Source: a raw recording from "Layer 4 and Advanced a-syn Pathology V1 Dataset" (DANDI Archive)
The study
Alpha-synuclein preformed fibrils, which seed Lewy-like aggregates, were injected into mouse primary visual cortex (V1), and neuronal calcium was imaged there in vivo in layer 4 (3-6 months after injection) and, in another mouse line, at an advanced stage of pathology.

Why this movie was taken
It is one of many recordings collected to follow V1 activity, not chosen for what it shows. It is a visual stimulation run (DG, read as drifting gratings; stimulus times not stored) in live Scnn1a-Cre:GCaMP8s mouse 1305, 3 months after injection; whether it received fibrils or was a control is not stated. Two-photon GCaMP8s, mainly in layer 4 excitatory neurons, brightens when they fire; it does not label aggregates. Left: fluorescence, fixed contrast. Right: dF/F of the same field against each pixel's 30th percentile in this clip, 0% black to +107% white; fine speckle is noise and embossed edges are tissue motion. The clip is an excerpt (raw frames 687-1286 of 1500, 10 Hz), 4 averaged per frame: 150 frames, 0.4 s apart, 0-59.6 s. Frames were rigidly aligned (largest shift 7 px) and smoothed; bleaching was not corrected. Scale is not recorded; orientation may be rotated or mirrored.

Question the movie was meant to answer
Which cells, if any, change in fluorescence during the visual stimulation run, when, and are any changes shared between cells?

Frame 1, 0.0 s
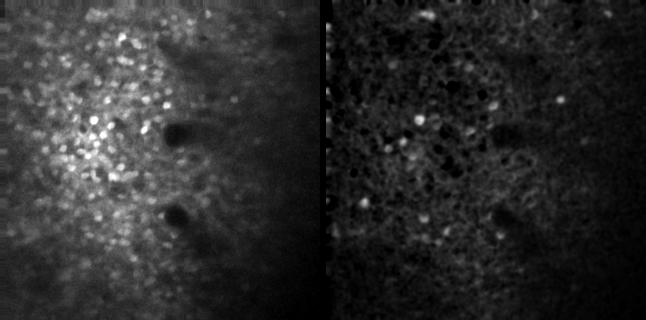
This is a sheet of mouse primary visual cortex, mainly layer 4 excitatory neurons whose small, densely packed cell bodies carry GCaMP8s. Layer 4 is a main target of visual thalamic axons and also receives strong local recurrent and inhibitory input. In mouse V1 generally, a drifting grating drives the subset of neurons tuned to its orientation, direction and retinal position. Spikes open voltage-gated calcium channels, calcium binds the sensor, and fluorescence jumps, then decays over some hundreds of milliseconds as calcium is cleared. The two round, unlabelled gaps are probably blood vessels cut across. The run asks which neurons fire, when, and whether they fire together; synuclein aggregates, if this mouse has any, are not visible.

At this moment activity is sparse. About a dozen or so scattered somata stand clearly above their own baselines, one strongly near the centre of the labelled patch, while many others are dark discs at or below theirs. The neuropil between them is slightly raised, perhaps from weak activity in dendrites and axons. Brightness in raw fluorescence alone does not mean firing, since expression and illumination differ across the field. With stimulus times missing, these active cells could be grating-driven or spontaneous.

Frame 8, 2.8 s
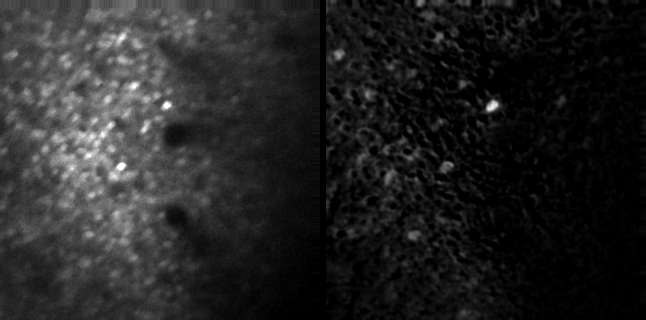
Activity passes between individual neurons rather than rising across the layer. The strongly active cell near the patch centre fades over about 2 s. Meanwhile a neuron in the upper part of the patch climbs from faint to bright by 0.8 s, then decays by about 2.4 s, as expected for a brief spike burst followed by calcium clearance. The neuron just above the upper vessel jumps at 0.8 s and is still bright at 2.8 s. GCaMP8s decays faster than that, so this cell probably kept firing. A third cell, below the centre, joins weakly at 0.8 s and persists, and one at the far edge of the patch appears by 2.0 s.

Two or three cells rising near 0.8 s could share grating drive, but one had already started and most neighbours did not join, so this is weak evidence of synchrony. From 2.0 s the tissue shifts, perhaps because the animal moved, so the crescent edges and widespread dimming cannot be read as silencing.

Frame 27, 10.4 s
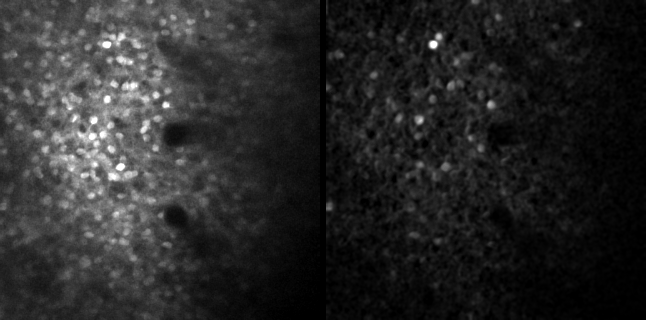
A new group of layer 4 neurons becomes active late in this interval, after several seconds in which few cells fired. At 5.2 s almost the whole sheet sits at or below baseline, apart from the neuron above the upper vessel, the one below the centre and a few faint somata. The vessel-side neuron dims after 4.0 s, rebounds briefly near 7.2 s and stays raised, so its firing probably slows and picks up again without stopping. The neuron below the centre stays raised until about 6.4 s, is faint by 8.0-8.8 s, then partly recovers.

A neuron in the upper patch switches on from 8.4 s and reaches the top of the dF/F range by 9.6 s; its immediate neighbour has joined by 10.4 s. The near-centre neuron active at the start fires again at 8.4 s and more strongly at 10.4 s. By then roughly a dozen scattered somata are moderately raised, several already faintly up at 9.2 s. This is better evidence for shared drive than before, perhaps a grating or a change in arousal, though many cells stay dark. The neuropil also rises around them, but its level fluctuates throughout, so it supports common input only weakly.

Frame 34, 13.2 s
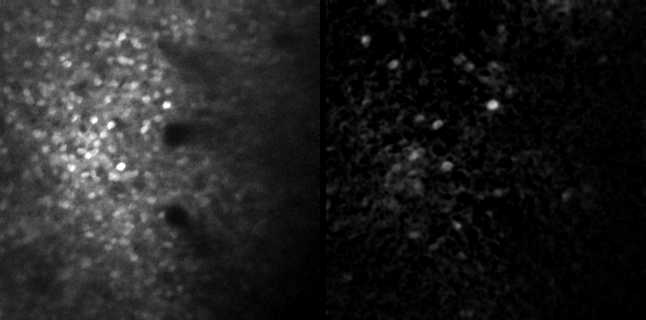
Active neurons hand over again: the group that was up at 10.4 s fades, and a different, scattered set of layer 4 cells takes its place. The upper pair is faint by 12.0 s, consistent with a burst that ended and calcium that cleared, although tissue motion at 10.8-11.2 s hides the exact decay. By 12.0 s a neuron at the upper margin of the patch and one at the top edge are up, and both fade by 13.2 s. A cell beside the central neuron switches on at 12.4 s and stays raised, then two cells in the upper patch join between 12.8 and 13.2 s. These staggered onsets suit differently tuned or independently driven cells better than one shared volley.

The vessel-side neuron dims, then brightens sharply from 12.8 s, so it probably resumed stronger firing. The neuron below the centre stays moderately active. A diffuse local rise beside it at 13.2 s could be neuropil activity, but the surrounding dimming suggests a focal-plane shift may contribute.

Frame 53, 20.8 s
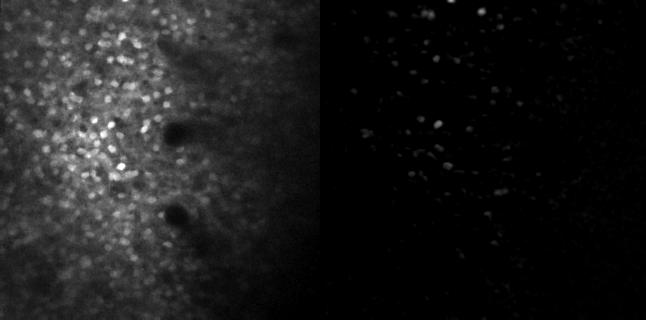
Firing moves to yet another subset of layer 4 neurons, and one central cell stays active throughout. The vessel-side neuron is still bright at 14.4 s, dim by 15.6 s and near baseline by about 17 s, so its firing bout has probably ended. The cell beside the centre strengthens as that one fades: it peaks around 16.8-18.4 s and then declines slowly. That is far slower than GCaMP8s decay, so spiking probably tapers over seconds. The neuron below it peaks earlier, around 14.4-15.6 s, and remains weakly raised.

A top-edge neuron is strongly active by 16.8 s. Then at 18.0 s about seven scattered neurons brighten within a single 0.4 s step, including a second near the top edge and two neighbours in the upper patch. The pair stays raised at 19.6 s and dims by 20.8 s. This selective but nearly simultaneous recruitment is the best sign so far of shared drive, such as a grating or arousal.

At 14.4 s the tissue moves. The field-wide darkening near 15.2 and 20.8 s is different: in-focus somata stay in place, so a fall in the diffuse calcium signal of axons, dendrites and out-of-focus cells probably explains it better than refocusing. In mouse V1 layer 2/3, neuropil fluctuations are coherent over at least 200 um [PMC5519560]. It does not show that these somata were inhibited.

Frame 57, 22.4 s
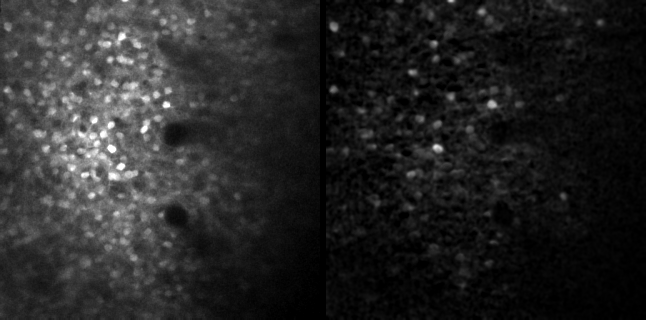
Layer 4 recruits a new scattered group within about a second, including a neuron that had gone quiet. The cell just above the upper vessel, near baseline since about 17 s, is clearly up at 21.6 s and still bright at 22.4 s, so it probably began another firing bout. A neuron in the upper patch follows, peaking at 22.0 s and slightly dimmer by 22.4 s, as does one high on the far edge. One just below the centre climbs from faint at 21.2 s to among the brightest at 22.4 s, while its long-active central neighbour stays weak. Cells at the near edge of the patch and a few isolated ones beyond the vessels also rise.

This tight cluster suits shared drive, such as a grating or arousal change, but onsets still differ by 0.4-0.8 s and most somata do not join. The diffuse signal recovers in the same second, across neuropil and weakly labelled tissue, with no matching displacement of the somata. Returning neuropil activity is therefore likelier than refocusing, and its coincidence with the new firing adds some support for a common input.

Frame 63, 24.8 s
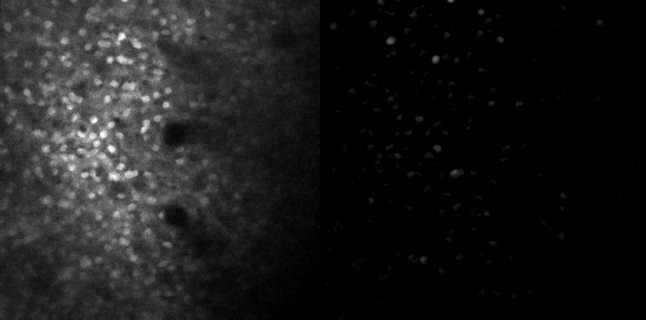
Firing keeps rotating through layer 4: the group that was up at 22.4 s winds down cell by cell while others take over. The neuron just below the centre dims within 0.8 s, fitting a brief burst followed by calcium clearance. The vessel-side neuron holds until 22.8 s and fades over about 2 s, so its spiking probably tapers. A cell slightly above the centre peaks at 23.2-23.6 s, and one on the upper far side of the patch jumps at 23.6 s. An upper-patch neuron builds more gradually to about 24.0-24.4 s. These spread-out onsets again argue against one shared volley.

The neuron lower in the patch that was active until about 20 s, bright in raw fluorescence at 22.4 s, sinks over about 1.6 s below its own baseline while neighbours do not. By 24.4 s its excess over the surrounding neuropil has roughly halved. Because adjacent somata keep their shape and brightness, it has probably paused sustained firing, which in this cell forms part of the baseline. From 24.4 s neuropil and weakly labelled tissue darken together, a fall in the shared diffuse signal that makes the late quieting look deeper than the somata alone would show.

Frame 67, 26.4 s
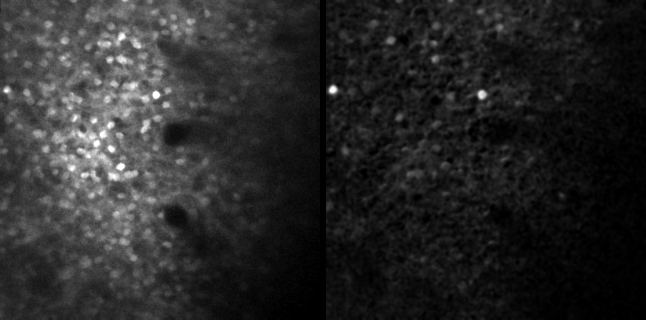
Two layer 4 neurons start firing strongly within about half a second of each other, while most neighbours do not. One at the far edge of the patch is faint at 25.6 s, bright at 26.0 s and brighter at 26.4 s. The other, above the upper vessel, appears at 26.0 s and surges by 26.4 s. It is a close neighbour of the vessel-side neuron noted before, which stays near baseline; I will call it the second vessel-side neuron. These steep rises fit spike bursts flooding the somata with calcium. At least three upper-patch cells also step up weakly at 26.0 s, so the near-coincidence across the patch favours shared drive, such as common tuning to a grating, over chance.

Two upper-patch neurons stay moderately raised, so they probably keep firing. The lower neuron that fell below baseline from 23.6 s regains its raw brightness in one 0.4 s step at 25.2 s while the field is still dark. That favours a firing pause and restart over refocusing. The diffuse signal then climbs by about a fifth to 26.4 s, in weakly labelled tissue too, alongside the new firing; because the somata stay in register, neuropil activity is likelier than movement.

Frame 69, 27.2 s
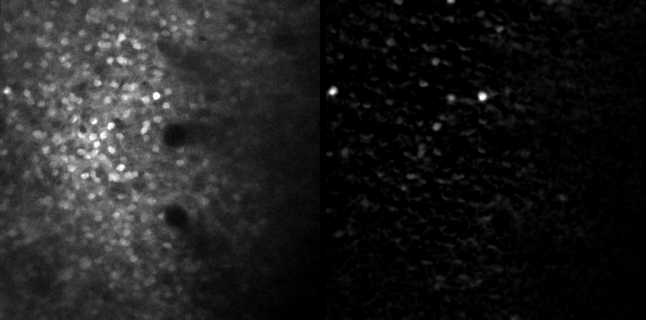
The two neurons that surged by 26.4 s keep firing while the rest of layer 4 stays sparse. The second vessel-side neuron remains at or near its brightest through 27.2 s. The one at the far edge of the patch holds to 26.8 s and then dims slightly. A single brief burst should have decayed noticeably over 0.8 s with GCaMP8s, so both somata are probably still receiving enough drive to keep spiking.

A neuron slightly above the centre joins them, climbing from faint at 26.4 s to clearly raised at 27.2 s. A close neighbour of the second vessel-side cell, toward the patch centre, also strengthens modestly. Because both rise while the field darkens, their firing is more believable than a focus change. One upper-patch neuron stays moderately active as another fades. This partial overlap could reflect a shared grating response, but the later joiners and the silent majority argue against a layer-wide volley. The darkening reaches neuropil and weakly labelled tissue; crescent edges show that some movement contributes, so it is not evidence of inhibition.

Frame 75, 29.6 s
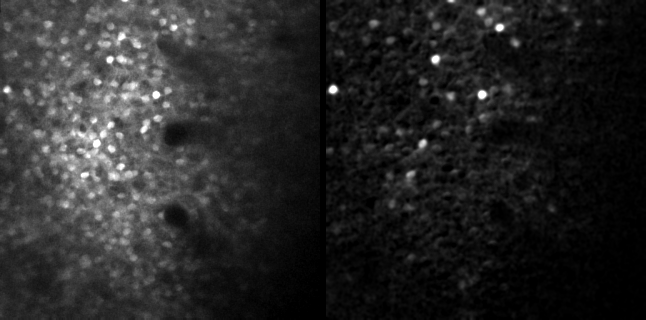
Layer 4 gives its clearest sign yet of shared drive: several scattered neurons increase firing together within about 0.8 s. An upper-patch neuron, only weakly raised since 27.2 s, rises at 28.8 s and is at the top of the dF/F range by 29.2 s. A neuron near the top edge follows almost the same course. One near the centre and another just below it step up at 29.2 s, to a lower level, and another top-edge cell joins at 29.6 s. The far-edge neuron, which had sagged by 28.0-28.4 s, regains strength at 28.8 s, and the second vessel-side neuron, active throughout, also brightens again after a slight dip.

This alignment would suit a new grating recruiting similarly tuned cells, though an arousal change or recurrent excitation could also produce it. The rises begin while much of the field darkens at 28.8 s, so focus alone is unlikely to explain them. Most somata still do not join, so the recruitment is selective. The embossed edges at 28.0 s show movement, which probably contributes to the diffuse rise then.

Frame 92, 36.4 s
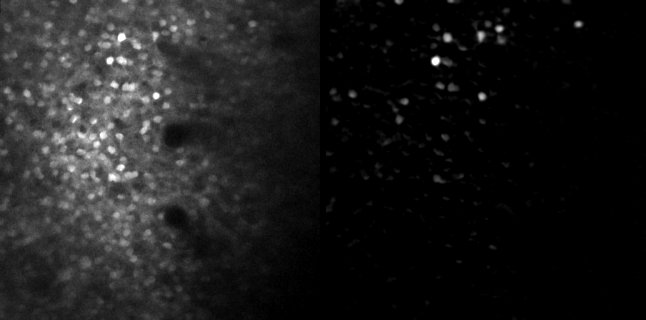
The coactive group seen at 29.6 s breaks up in stages as its layer 4 neurons stop firing at different times. The two cells near and just below the centre fade gradually and are largely lost by 32.8 s, and the far-edge neuron weakens from 32.0 s. The second vessel-side neuron and the top-edge neuron stay near the top of the dF/F range until about 36 s. The upper-patch neuron remains there throughout. With GCaMP8s, which falls by half in about 0.2 s [PMC10060165], 7 s of signal implies repeated spiking rather than slow clearance after one burst. Unequal durations weaken the case for a single shared grating response, although recurrent input or adaptation could prolong or curtail individual cells.

Other neurons join meanwhile. A close neighbour of the upper-patch cell and a small cluster below it rise weakly from 32.0 s, and another cell just above it is strongly active by 34.0 s, as is an isolated neuron beyond the patch. Nearby, overlapping activity suits local shared input, but does not prove it. Between 36.0 and 36.4 s the second vessel-side, top-edge, isolated and late-joining upper cells all begin to fall together, by far more than the drop in neuropil beside them. That hints at a shared loss of drive. The diffuse signal falls at the same time while somata stay sharp, so refocusing is an unlikely cause.

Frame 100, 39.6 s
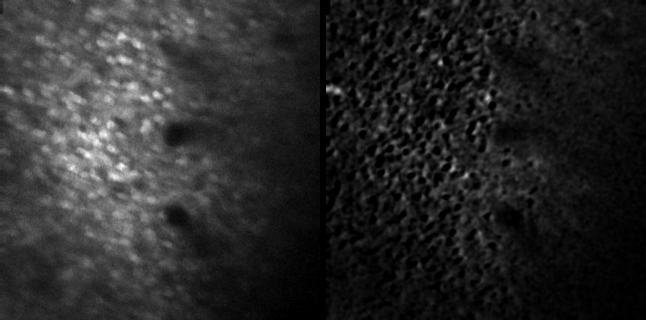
Layer 4 activity narrows to a few persistent neurons as the loose upper-patch group falls silent. The cells near the top of the patch and the weaker pair below the bright upper-patch neuron fade between 36.8 and 38.4 s. The upper-patch neuron, active since about 29 s, holds until 38.0 s and is still raised at 39.2 s, so its spiking probably tapers. The second vessel-side neuron continues at a moderate level, and the isolated one weakens late.

A neuron at the far edge, at the same site as the one that weakened from 32.0 s, climbs from faint at 37.2 s to bright by 37.6-38.0 s and stays up, probably through repeated firing. Its rise while others decline fits independent drive or different tuning better than one shared signal.

At 39.6 s the somata smear and nearly all appear as dark pits with bright surrounds. This is abrupt brain motion, perhaps from locomotion or grooming, and says nothing about whether firing stopped.

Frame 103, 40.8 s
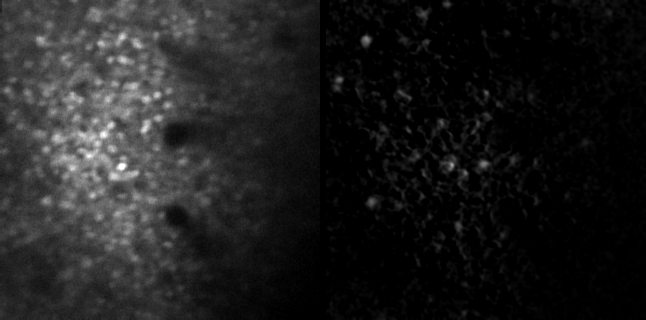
Three layer 4 neurons brighten almost together as the tissue settles: two on the side of the patch away from the vessels, one high and one low, and one below the centre on the vessel side. All are faint or weak at 40.0 s, peak as compact, filled somata at 40.4 s and are dimmer by 40.8 s, which fits spike bursts followed by calcium clearance, though a fall to about half leaves room for further spikes. They brighten while most of the field darkens, so a focus change is unlikely to explain them. The shared timing could reflect a grating, or arousal linked to the movement, but returning registration makes the exact onsets uncertain.

The bright neighbour of the vessel-side member gains signal by 40.8 s, but as an uneven ring, so displacement may contribute. The far-edge neuron fades across these frames while a cell a short way above it begins to rise. The second vessel-side and upper-patch neurons emerge from the motion weak or near baseline. Their bouts have probably waned, though the moment is hidden. The late darkening reaches weakly labelled tissue and is not evidence of inhibition.

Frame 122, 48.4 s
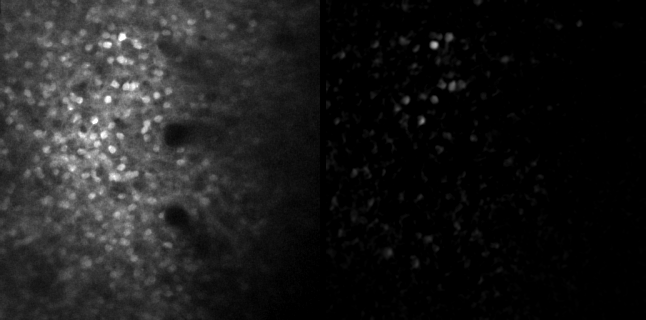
Layer 4 passes through a lull, then recruits a new group concentrated in the upper patch. After motion distorts the somata until about 42.0 s, few cells remain above baseline at 43.2-44.8 s. One is the low neuron from the 40.4 s group, which brightens again near 42.0 s and is still weakly raised at 44.4 s, so it probably kept spiking. The neuropil reaches its lowest level of the movie near 45 s, in weakly labelled tissue too, yet somata look sharp and in place. A deep fall in diffuse calcium activity is therefore more plausible than refocusing, and it fits the scarcity of active somata. The neuron below the centre is one of the few to flash in it, at 45.6 s.

At 46.0 s, as the diffuse signal recovers, a neuron near the top jumps and an adjacent pair below it comes up. The top neuron reaches the top of the dF/F range by 46.8 s and dims by 48.4 s; the pair persists, implying repeated firing. A small group lower in the patch fades by 48.4 s as others nearer the pair strengthen. Overlapping activity among neighbours suits shared drive, perhaps a grating, but unequal courses suggest differing tuning or inputs.

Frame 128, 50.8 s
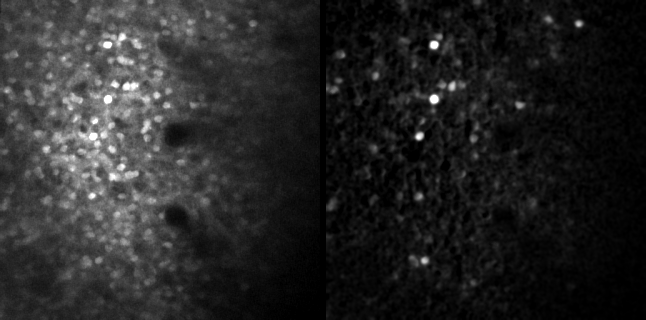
Layer 4 recruits more neurons over about 2 s, and several build up together while already active ones keep firing. The top neuron of the patch returns to the top of the dF/F range by 48.8 s and stays there, so its bout continues. An upper-patch neuron nearer the centre strengthens from 49.2 s to its maximum by 50.4 s. Another, lower still, climbs from faint at 49.6 s to bright at 50.8 s, and one below that and one low in the patch are up by 50.0 s. GCaMP8s rises quickly, so these ramps probably reflect accumulating spikes. The isolated neuron and one above and beyond the upper vessel also strengthen, and of the adjacent upper-patch pair one member builds to strong activity by 50.4 s while the other merely persists.

Overlapping rises across distant cells, most of them stepping up at 50.0 s, suit shared drive, such as a grating or arousal. Neuropil rises too, leaving the vessels dark, and does so without a change in soma sharpness. Input and local dendritic activity could therefore contribute, as expected if the layer receives a common input that only some neurons convert into strong firing.

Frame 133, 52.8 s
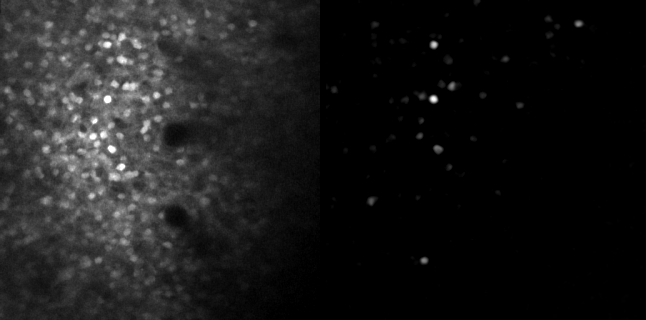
Firing changes hands near the centre of the patch while layer 4's longest-running bouts continue. The near-centre neuron that had built up by 50.8 s holds until 51.2 s, then loses about half its signal by 52.4 s and three quarters by 52.8 s. Its spiking probably slowed sharply or stopped in stages, since GCaMP8s alone would fall faster. Just below it another neuron is faint at 52.0 s and clearly up by 52.4 s, while a cell lower on the side away from the vessels climbs from 51.6 s. The upper-patch neuron stays near its maximum and the top neuron dims only late, so both probably kept spiking.

Neighbours falling and rising within about a second fit differing tuning or inputs better than one shared signal, though a grating change could produce such a swap. The neuropil rise at 52.0 s is brief. At 52.8 s the diffuse signal drops across the field, including weakly labelled tissue, while active somata stay sharp. Neuropil therefore probably loses activity here; refocusing would have blurred or exchanged the somata. This is not direct evidence of inhibition.

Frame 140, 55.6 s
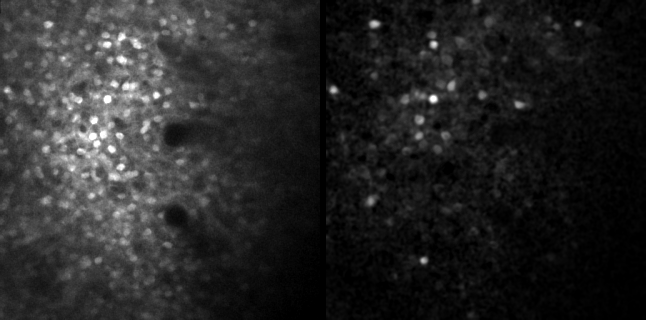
Layer 4 recruits a broad but selective group within about 0.8 s while its longest-running bout goes on. Two neurons are new, one at the far edge of the patch and one high on the same side: both are undetectable at 53.6 s, up by 54.4 s and strong by 54.8-55.2 s. At least five others step up with them at 54.0 s, among them the top neuron, the near-centre neuron, one low in the patch and the upper-patch neuron, which had dipped at 53.6 s and returns to its maximum. Such a shared onset across distant cells suits common drive, such as a grating, and the diffuse signal recovers in the same step. The far-edge cell dims by 55.6 s although the field brightens, so its firing has probably slowed, while the upper one stays raised.

The neuron below the centre peaks near 53.6 s and is nearly gone by 54.8 s, a brief bout. The cell between it and the centre fades to 53.6 s, then rebounds at 54.4 s. At 55.6 s two near-centre neurons strengthen and neuropil rises around them. Local input activity could explain that, and the somata show no shift that would account for it.

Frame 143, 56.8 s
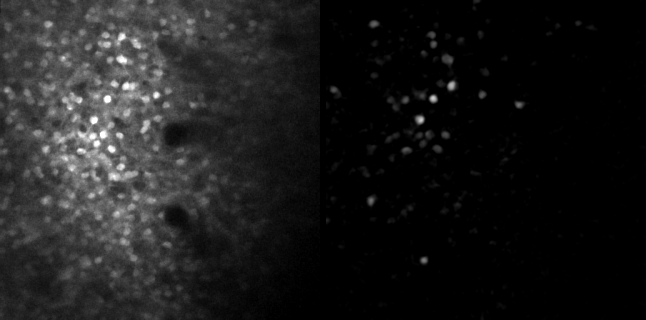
Layer 4 shifts its strongest firing toward the middle of the patch as several neighbours build up together and others wind down. A near-centre neuron jumps from moderate at 55.6 s to the top of the dF/F range by 56.0-56.4 s and is still bright at 56.8 s. A cell on the vessel side of the upper-patch neuron brightens over the same steps, and one on its other side rises at 56.0 s but fades by 56.8 s. The upper-patch neuron stays strong, so its spiking probably continues. Near the top, one neuron drops by 56.0 s as the cell just above it comes up, and the far-edge cell keeps fading, fitting a bout that has ended.

The neuron below the centre turns into a dark disc by 56.0 s, well below its own baseline while neighbours brighten, so it has probably paused again. This local overlap suits shared input, perhaps a grating, but courses remain unequal. The diffuse signal seen at 55.6 s falls by 56.8 s, in weakly labelled tissue too, while somata stay sharp. The fall follows the build-up of firing and fits a decline in neuropil activity better than refocusing.

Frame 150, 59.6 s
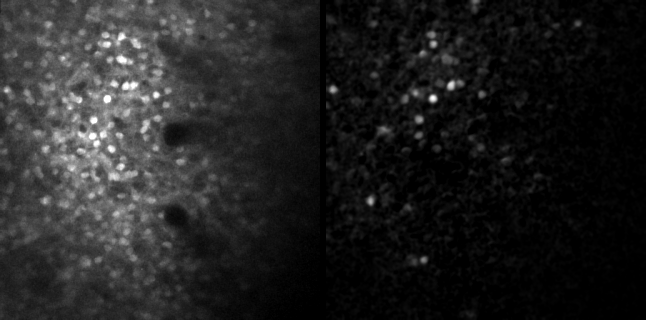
Layer 4 ends the clip with another selective, overlapping recruitment. At 57.6 s about seven neurons step up within 0.4 s, including one at the far edge, one near the top, one beside the upper-patch neuron, the second vessel-side neuron and one just below the near-centre cell. Several strengthen further to 58.4 s, with a similar background. A close neighbour of the cell on the vessel side of the upper-patch neuron joins by 58.8 s. Their alignment suits shared drive, such as a grating or arousal, but most somata stay quiet and several recruits weaken by 59.6 s. The upper-patch neuron remains near maximum, probably through repeated spiking, while the near-centre neuron fades slowly. The cell above and beyond the upper vessel is lost by 58.4 s, whereas the isolated neuron dips and recovers.

The field-wide darkening at 57.2 s lifts within one frame, as firing restarts. Such dips recur through the minute, many of them about 4 s apart, with the in-focus somata unmoved. A 4 s rhythm also appears in three other grating runs of this study but not in two spontaneous runs, so stimulus pacing probably contributes to the diffuse signal. Over the minute, small changing groups fire together, alongside a few long individual bouts; without stimulus times no single cell's response can be tied to a grating.

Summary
Layer 4 excitatory neurons in V1 integrate thalamic, recurrent and inhibitory input. When they spike, calcium enters and GCaMP8s brightens, then fades as calcium is cleared. Over the minute, activity stayed sparse and moved among small, changing subsets while most somata remained near baseline. Scattered neurons were active at 0 s, and new groups formed near 10.4, 18.0 and 22 s. Two distant cells surged at about 26.0-26.4 s. Several more rose together at 28.8-29.6 s; some faded by 33 s, four began to fall together at 36.0-36.4 s, and one lasted to about 39 s. After motion at 39.6-42 s and a lull, an upper-patch group formed from 46 s and widened at 50.0-50.8 s. Further groups of about seven neurons stepped up at 54.0 and 57.6 s. Some neurons showed transients of a second or two. Others stayed bright for many seconds, which implies repeated spiking because GCaMP8s falls by half in about 0.2 s [PMC10060165]. A diffuse signal also rose and fell across neuropil and weakly labelled tissue. It changed silent somata and the neuropil around them by similar absolute amounts, and most dips left somata sharp and in place. Neuropil and out-of-focus activity probably explain it better than refocusing or a light change; movement matters mainly near 2-3, 11, 14 and 40-42 s.

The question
The movie answers this partly. It clearly shows that individual neurons change, and when: the vessel-side neuron (0.8 to about 15 s, with varying strength, and 21.6-24 s), its separate neighbour (26.0 to about 39 s), the far-edge cell (26.0 s and in later bouts), an upper-patch neuron (28.8 to about 39 s) and another (49.2-59.6 s). Some changes are shared within small groups, best seen at 18.0, 28.8-29.6, 50.0-50.8, 54.0 and 57.6 s. Other onsets differ, offsets usually differ more, and no layer-wide volley of somata appears. The movie alone cannot say that gratings caused these events, because stimulus times are missing. Comparison helps: the diffuse signal carries a weak rhythm of about 4 s here and in three other grating runs, but not in two spontaneous runs. Grating pacing is therefore a probable contributor to the shared part, while arousal, recurrent input and chance remain possible for individual cells. Nor does the movie show any effect of synuclein, since treatment is unstated.

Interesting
First, the diffuse signal may be a population response to the stimulus cycle. In mouse V1 layer 2/3, neuropil responds to gratings more reliably than single somata do [PMC5519560]. I am moderately sure of the 4 s rhythm, because it is weak in this clip but recurs across grating runs; timing of individual soma onsets here gives no consistent answer. Recorded stimulus times, or gratings at a different interval, would test it.

Second, some neurons fire in bouts of 7-10 s, such as the upper-patch cells from 28.8 and 49.2 s. This could reflect prolonged or repeated stimulation, recurrent excitation or altered excitability. I am fairly sure of the duration, but not the cause. Cells at the same sites also reappear with different partners: the far-edge site from 26.0, 37.6 and 54.0 s, and a top-patch site near 10 s and again from 46 s. Tuning curves and trial-shuffled correlations in fibril and control mice would separate flexible ensembles from differing tuning.

Third, the neuron below the centre fell below its own baseline more than once, most clearly at 23.2-24.8 s and again near 48-52 and 56 s, while neighbours kept their brightness. It recovered in a single 0.4 s step at 25.2 s, during field dimming. It probably fires continuously and pauses through inhibition or lost drive. I am moderately sure that the dips are real, but not of the cause. Cell-attached recording, or a calcium-insensitive reference label, could confirm it.

